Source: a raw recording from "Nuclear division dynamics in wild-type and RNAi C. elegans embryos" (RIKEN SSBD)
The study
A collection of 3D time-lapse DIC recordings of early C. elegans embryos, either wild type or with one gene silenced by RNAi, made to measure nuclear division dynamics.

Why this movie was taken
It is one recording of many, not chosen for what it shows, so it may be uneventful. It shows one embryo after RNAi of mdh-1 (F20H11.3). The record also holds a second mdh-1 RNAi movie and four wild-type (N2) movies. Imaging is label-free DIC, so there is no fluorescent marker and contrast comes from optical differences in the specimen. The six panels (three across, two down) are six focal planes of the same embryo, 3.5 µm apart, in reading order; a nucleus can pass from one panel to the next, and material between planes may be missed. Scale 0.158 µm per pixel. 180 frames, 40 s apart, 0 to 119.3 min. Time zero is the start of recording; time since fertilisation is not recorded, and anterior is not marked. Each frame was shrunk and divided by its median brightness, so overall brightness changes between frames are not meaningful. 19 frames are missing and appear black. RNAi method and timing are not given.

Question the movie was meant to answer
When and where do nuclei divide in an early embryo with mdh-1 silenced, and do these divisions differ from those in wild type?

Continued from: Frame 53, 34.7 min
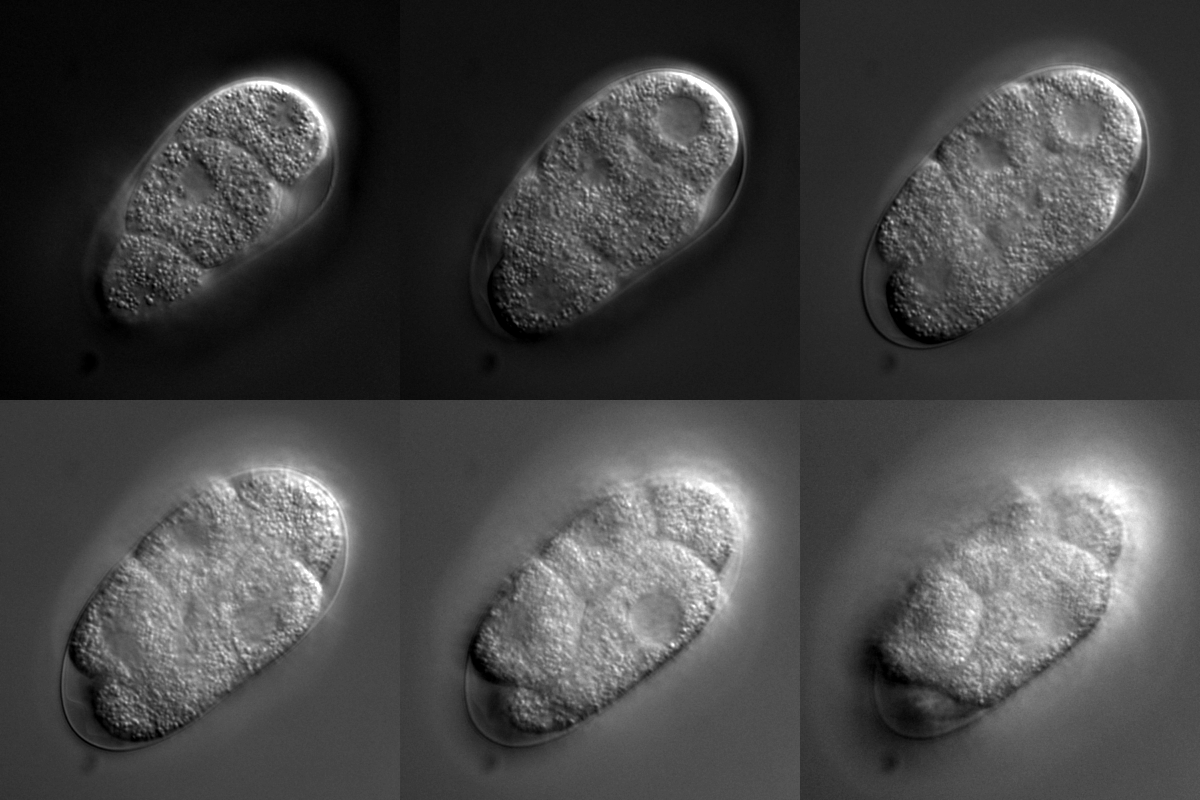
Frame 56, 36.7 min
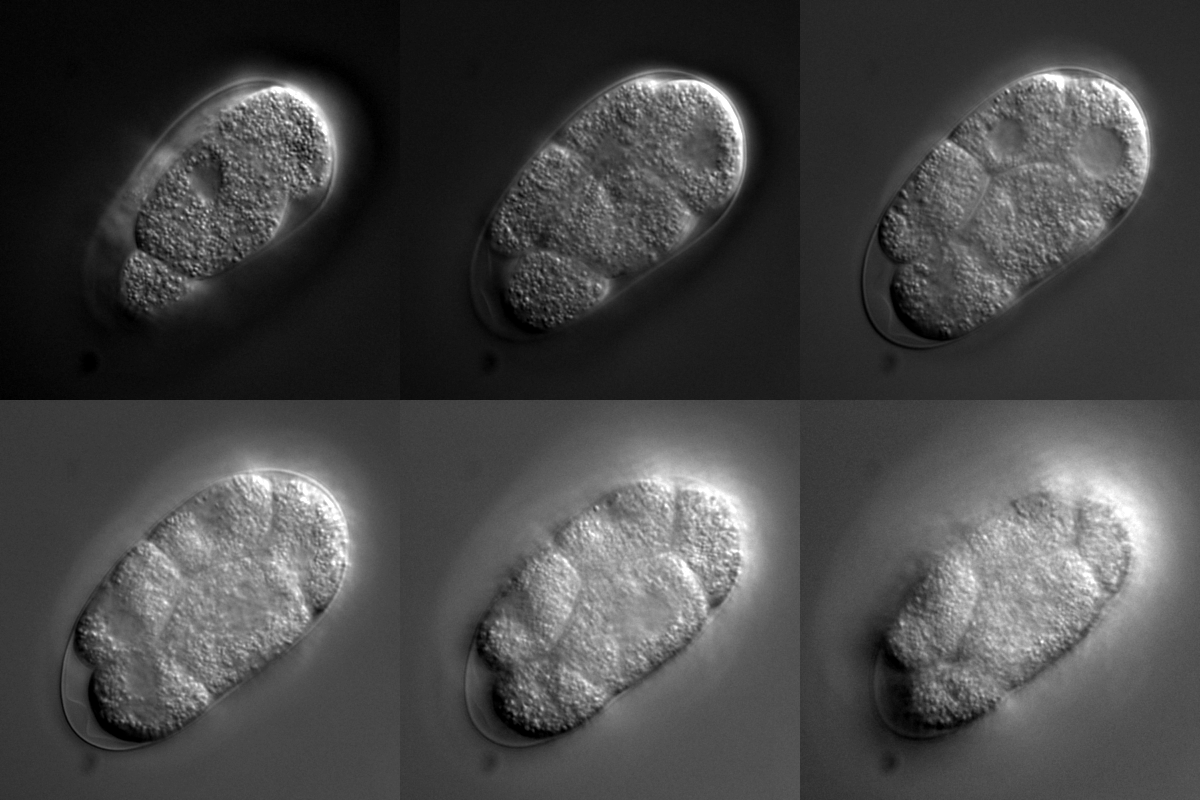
EMS is now entering mitosis while P2 stays in interphase, so division order remains AB daughters, EMS, then P2. EMS's round nucleus is crisp at 34.7 min, softens at 35.3 and is only a blurred pale patch by 36.0-36.7 min, so its envelope is probably breaking down. P2's nucleus keeps its outline.

The AB daughters are finishing division. By 36.7 min, boundaries outline ABa's daughters in several planes. The EMS-side one now reaches the deepest plane, probably settling as it relaxes after furrowing. ABp has a clear nucleus-like area in the shallowest plane and a sharpening round one on its free flank beside P2, best read as daughter nuclei re-forming by nuclear import. A curved boundary appearing between them in depth at 36.0 min fits ABp's cytokinesis, though it could be EMS's upper surface. ABp's shallow daughter also draws away from the shell on that flank, as oblique division and skewing would produce. No delay is obvious after mdh-1 RNAi.

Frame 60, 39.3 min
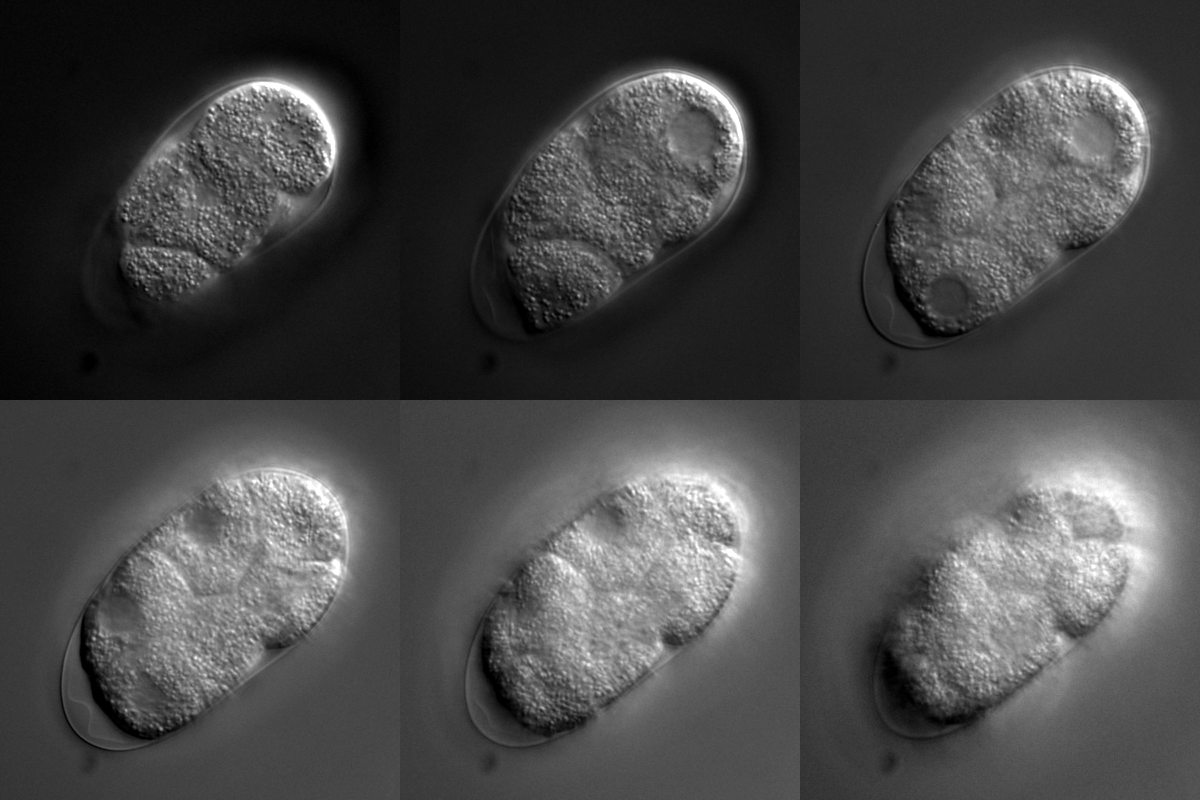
EMS is dividing into MS, toward the anterior, and E, beside P2. By 38.0 min EMS is stretched along the embryo, and its posterior part pushes a dome beneath P2, squeezing P2's deep side into the posterior corner. By 38.7 min a notch opens on EMS's free flank, and it deepens sharply by 39.3 min across several planes. This is probably an actomyosin furrow across a spindle along the embryo's long axis; in other work, Wnt and Src signals from P2 orient that spindle (PMC11030239). No complete MS-E boundary can be traced in the middle planes, so cytokinesis is probably unfinished.

P2 keeps a large, round nucleus in the upper planes close to the posterior end, so envelope breakdown has not occurred. At the anterior end the two ABa daughters are in interphase: the shallower one's nucleus is now sharp and near its free surface, and the cleft between these sisters smooths, probably as tension relaxes after their division. EMS furrows about 16 min after P1 and 4-5 min after ABa, preserving the expected order despite mdh-1 RNAi.

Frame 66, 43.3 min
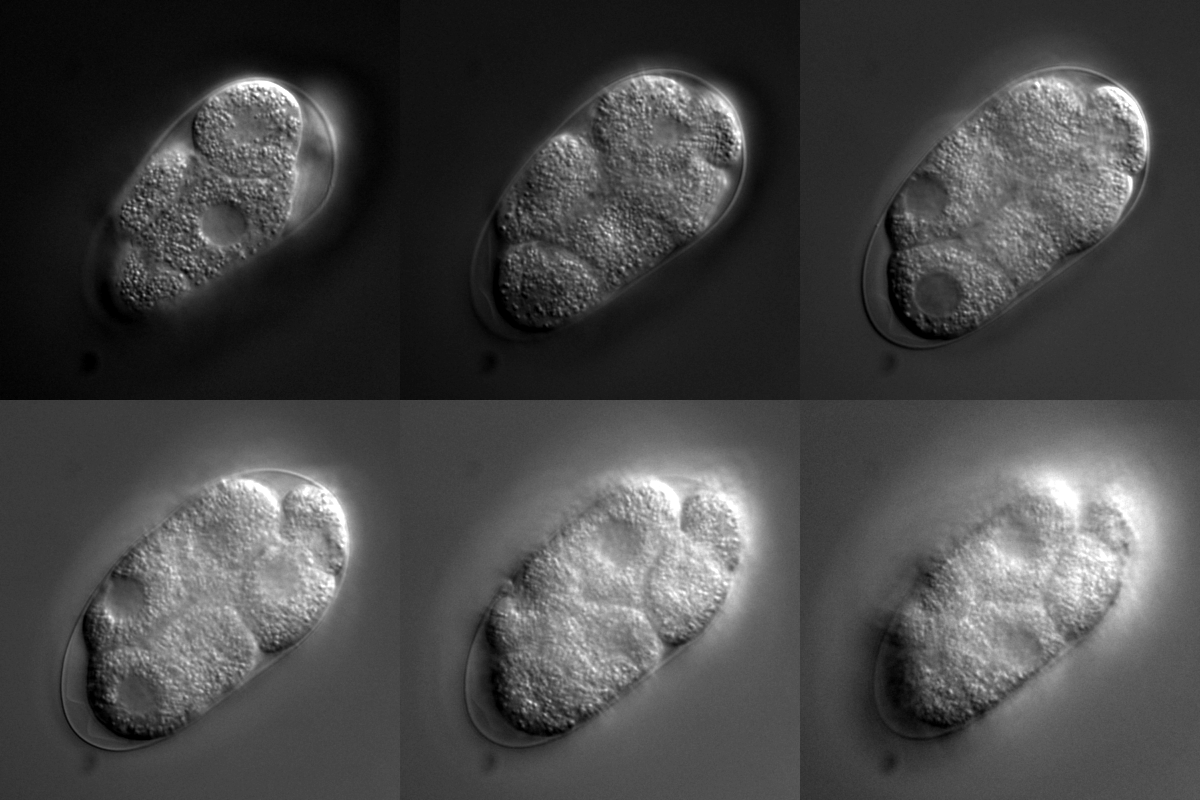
EMS has finished dividing, and P2 follows at once, bringing the embryo to eight cells. A curved boundary between MS and E is clear in the deep middle planes by 40.0-40.7 min. E, rounded against P2, rebuilds its nucleus from about 40.7 min, and that of MS appears in the deepest planes by 42.0-43.3 min.

P2's nucleus is round at 40.0 min, turns uneven by 41.3 min and is replaced by a clear streak at 42.0 min, probably its anaphase spindle. By 42.7 min the upper part of P2 has rounded up and left the shell, and a deep cleft sets off a smaller lobe in the posterior corner beside E. These are C, shallow and larger, and P3, the smaller germline daughter. A narrow granule-poor bridge still links them at 43.3 min, so cytokinesis may be incomplete. P2 furrows about 4 min after EMS, close to the delay of roughly 5 min usual in other work, so this germline step shows no lag after mdh-1 RNAi.

The four AB granddaughters stay in interphase; ABp's shallow daughter has a crisp nucleus in the uppermost plane from 41.3-42.0 min.

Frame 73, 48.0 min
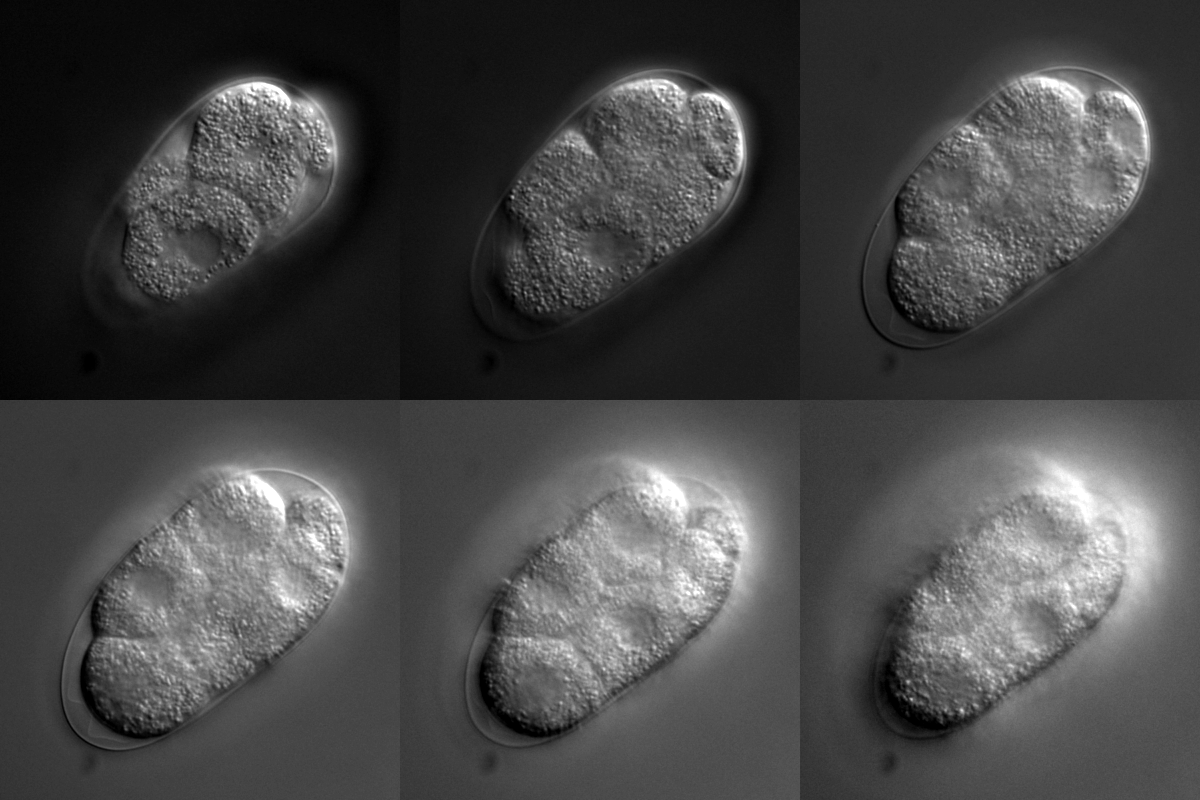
The embryo is at the eight-cell stage: P2's daughters rebuild their nuclei while the four AB granddaughters approach mitosis together. C's nucleus is a distinct disc in the uppermost plane by 45.3 min and P3's appears by 46.0-47.3 min, so P2's division is complete. E's nucleus is clear in the middle planes and MS's in the deepest.

The blastomeres also shift. ABp's shallow daughter slides anteriorly over the ABa daughters, its nucleus moving 5-6 µm, while the nucleus of ABa's shallower daughter, sharp in the upper-middle planes at 43.3-44.7 min, sinks deeper. At the other end P3 rises into the upper planes. Opposite depth movements at the two ends suggest that the cell mass is tilting within the shell, along with cell slippage. C's nucleus softens at 47.3-48.0 min, probably through this shift in depth.

By 48.0 min the nuclei of all four AB granddaughters are enlarged, irregular or fading. This fits prophase or envelope breakdown, although depth changes contribute. E, MS, C and P3 do not visibly join them. The AB lineage is thus again dividing as a near-synchronous group after mdh-1 RNAi.

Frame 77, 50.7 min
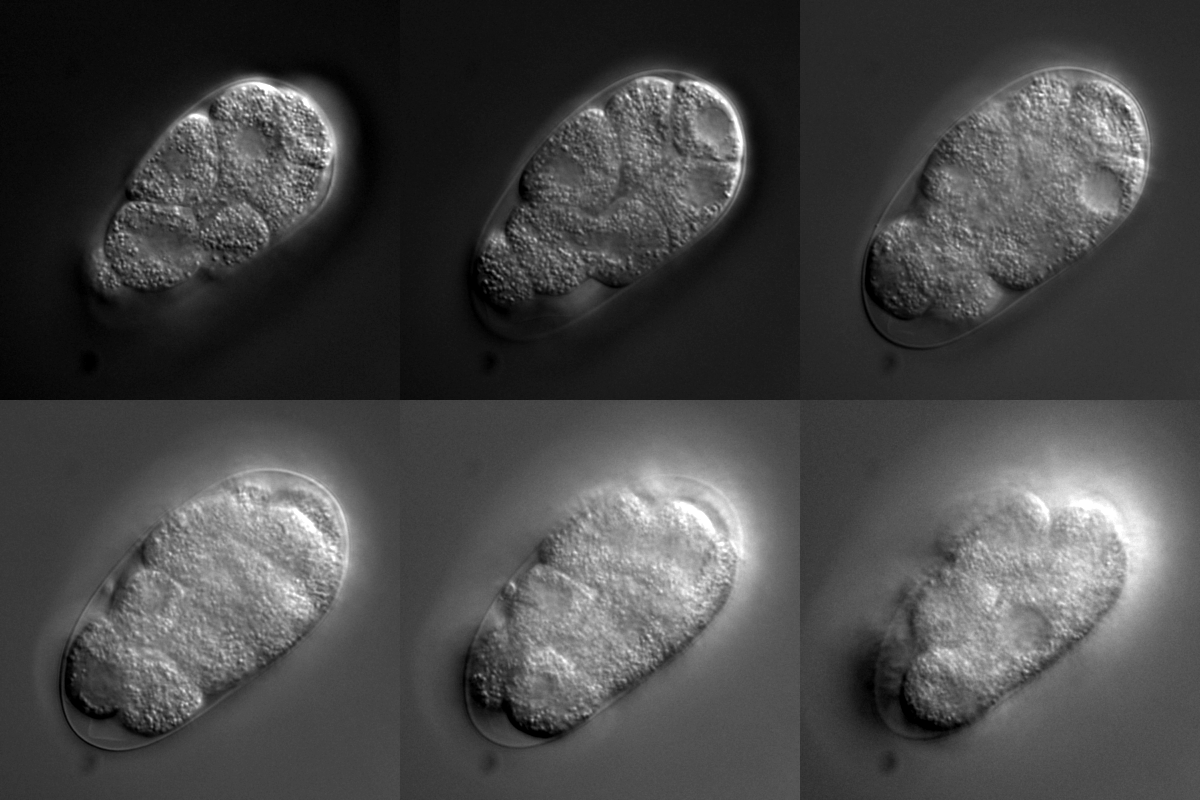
The four AB granddaughters divide together, while C, P3, E and MS remain in interphase. ABp's shallow daughter is clearest: its round nucleus flattens into a clear streak by 49.3-50.0 min, probably the anaphase spindle, and by 50.7 min a boundary splits the cell. ABa's shallower daughter stretches toward the anterior shell by 49.3 min, and by 50.0 min a cleft separates two anterior lobes. ABa's other daughter shows separate clear areas in upper and deeper planes, probably a division in depth. ABp's deep daughter elongates along its flank with a clear streak, and a notch cuts into it in the deepest plane by 50.7 min.

The neighbours make good internal clocks. E keeps a crisp nucleus beside P3's round one in the upper planes at the posterior end, C regains a clear nucleus in the uppermost plane, and MS's remains visible deep down. Their persistence fits shorter cycles in the AB lineage; in other work, unequal inheritance of cell-cycle regulators contributes.

AB furrows come 15-16 min after the previous AB round and 7-8 min after P2's, so the usual order, P2 before this AB round, is preserved after mdh-1 RNAi.

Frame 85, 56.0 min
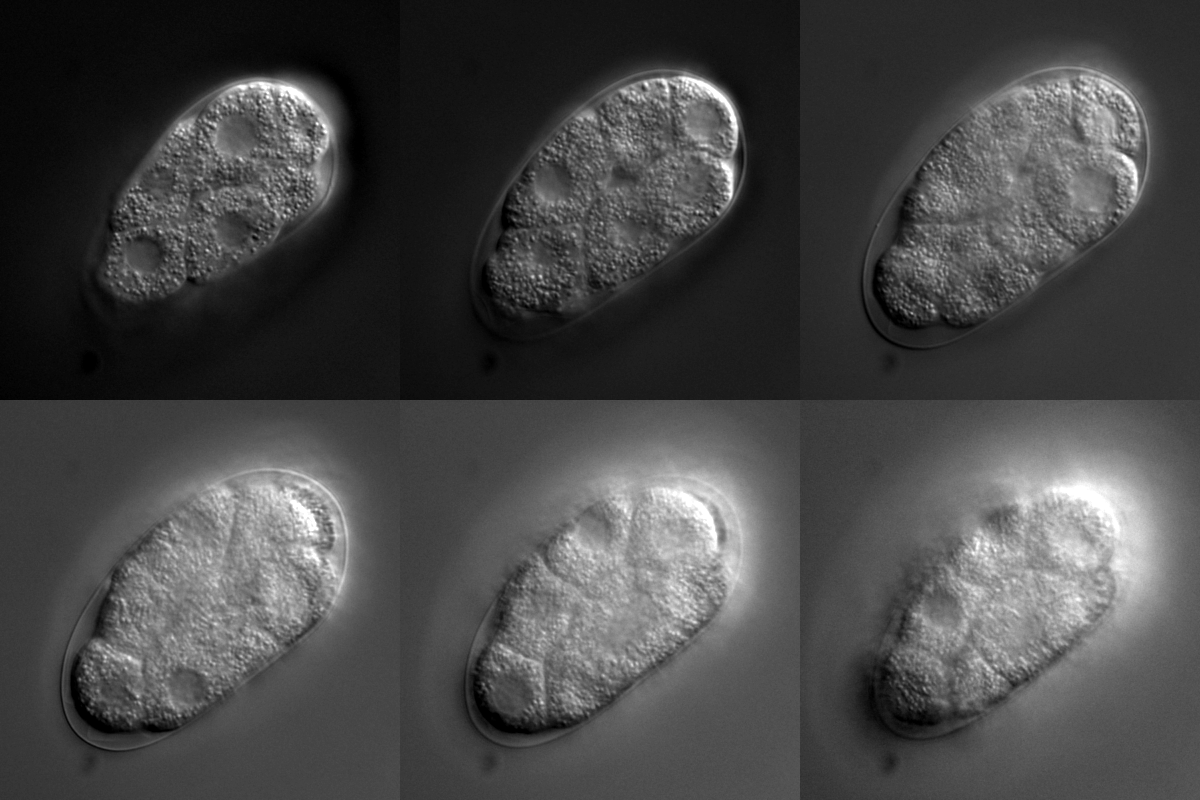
The embryo has come through the AB division with about twelve cells: eight AB descendants plus MS, E, C and P3. By 53.3 min a continuous boundary separates the two cells at the anterior end in the deeper planes, each with a clear nucleus, so ABa's shallower daughter has completed cytokinesis. The notch in ABp's deep daughter also becomes a full boundary with a nucleus on each side. Across the AB cells, nuclei sharpen between 53.3 and 56.0 min as nuclear import rebuilds them. The daughters meanwhile flatten together, so the clefts along the flank and at the anterior end grow shallower.

C's nucleus swells in the uppermost plane and P3's stays round in the posterior corner, both in interphase. MS's nucleus, visible in the deepest plane at 53.3-54.0 min, is lost by 56.0, and E's, crisp until about 55.3, softens. MS is therefore probably entering mitosis about 17 min after EMS furrowed, with E close behind; a depth shift could contribute. MS leading E is the usual order in other work. No division delay stands out after mdh-1 RNAi.

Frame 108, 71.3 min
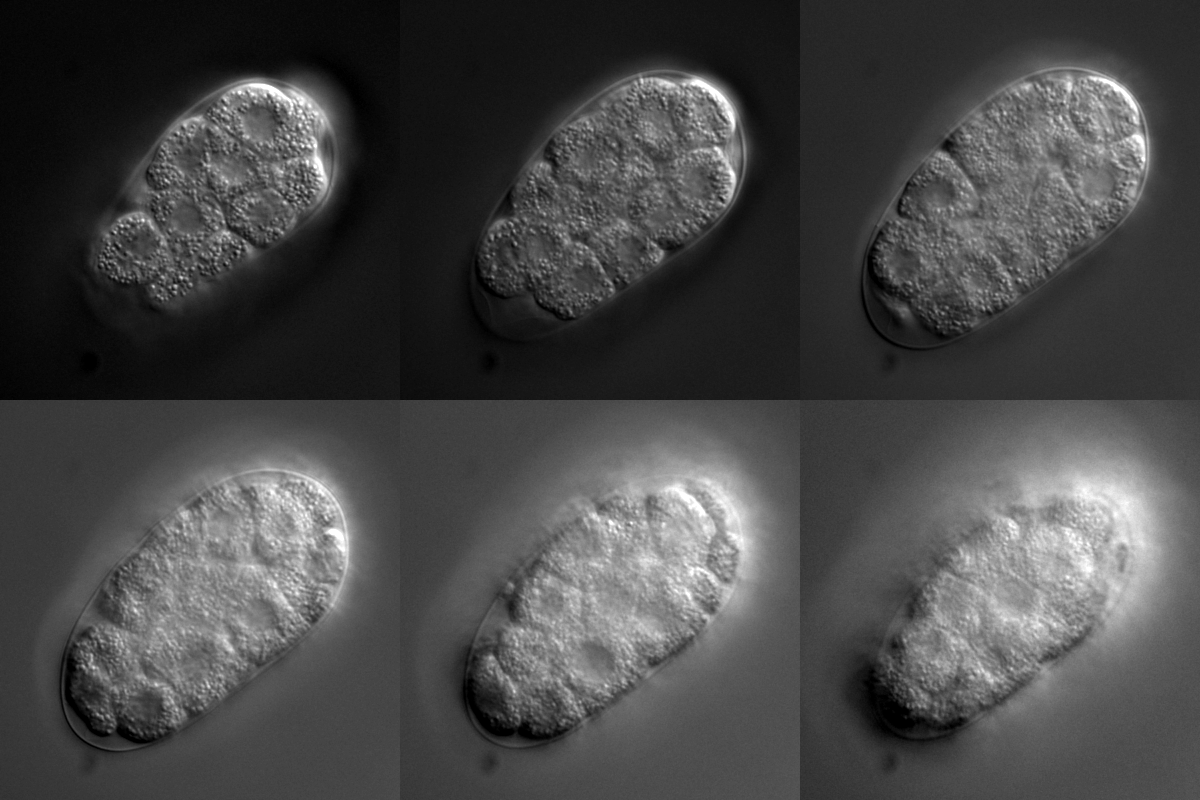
The embryo goes from about twelve cells to roughly 22-24 as its lineages divide in turn. MS and E go first. By 58.0 min a deep cleft opens between them on their flank, with both nuclei lost or fading, and by 60-61.3 min a second boundary lies posterior to it. E's daughters then have nuclei, one beside this flank at mid-depth and one nearer P3, so E has divided at about 60 min.

C follows. Its nucleus, the largest in the uppermost plane, turns irregular at 61.3 min and becomes a streak at 62.0-62.7 min; a cleft and two separate nuclear areas are present by 63.3-64.0 min. C therefore divides about 20 min after P2, and its cytokinesis explains the cleft among the upper cells.

AB descendants remain in interphase until about 66 min. Between 66.0 and 69.3 min their nuclei disappear and the anterior surface breaks into small rounded lobes; by 71.3 min the daughters have rebuilt nuclei. This AB round comes 17-18 min after the last, a modest lengthening. P3's nuclear area elongates at about 69 min, so P3 may be dividing too. No division arrest is evident after mdh-1 RNAi.

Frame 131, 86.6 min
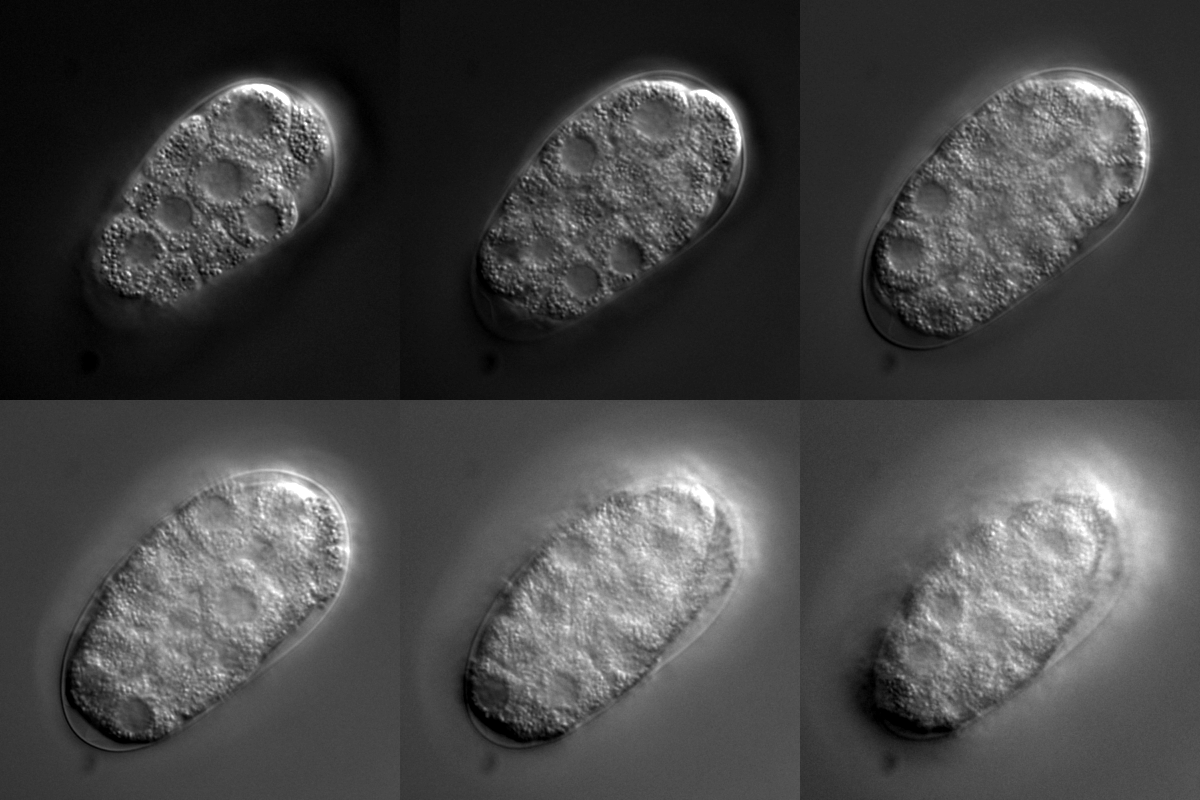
The AB and C descendants are in a long interphase while, in the interior, E's daughters begin to move inward. The two E nuclei lie beside the flank at 74.6 min, at mid-depth; by 86.6 min the more anterior has moved about 3.5 µm toward the embryo's centre and the more posterior about 2 µm, with little change in depth. In other work, these cells are the first to ingress, at the 26-cell stage (PMC4152275), so this is probably the start of gastrulation. Apical constriction usually drives it, but I cannot see that here.

AB and C nuclei stay visible and several enlarge, reaching crisp, wide discs in the upper planes by 86.6 min, probably through nuclear import. Anterior clefts shallow by 74.0-76.6 min as cells flatten together. No synchronous AB mitosis is visible 18-20 min after the last round, so this cycle is longer.

In the deepest plane, a large central nucleus fades after about 78 min, a sharp cleft borders its rounded cell at 81.3 min, and smaller discs replace it by 84.6. This is probably an MS daughter dividing 22-24 min after MS, as in other work (PMC4152275). mdh-1 RNAi has arrested neither development nor, apparently, gastrulation.

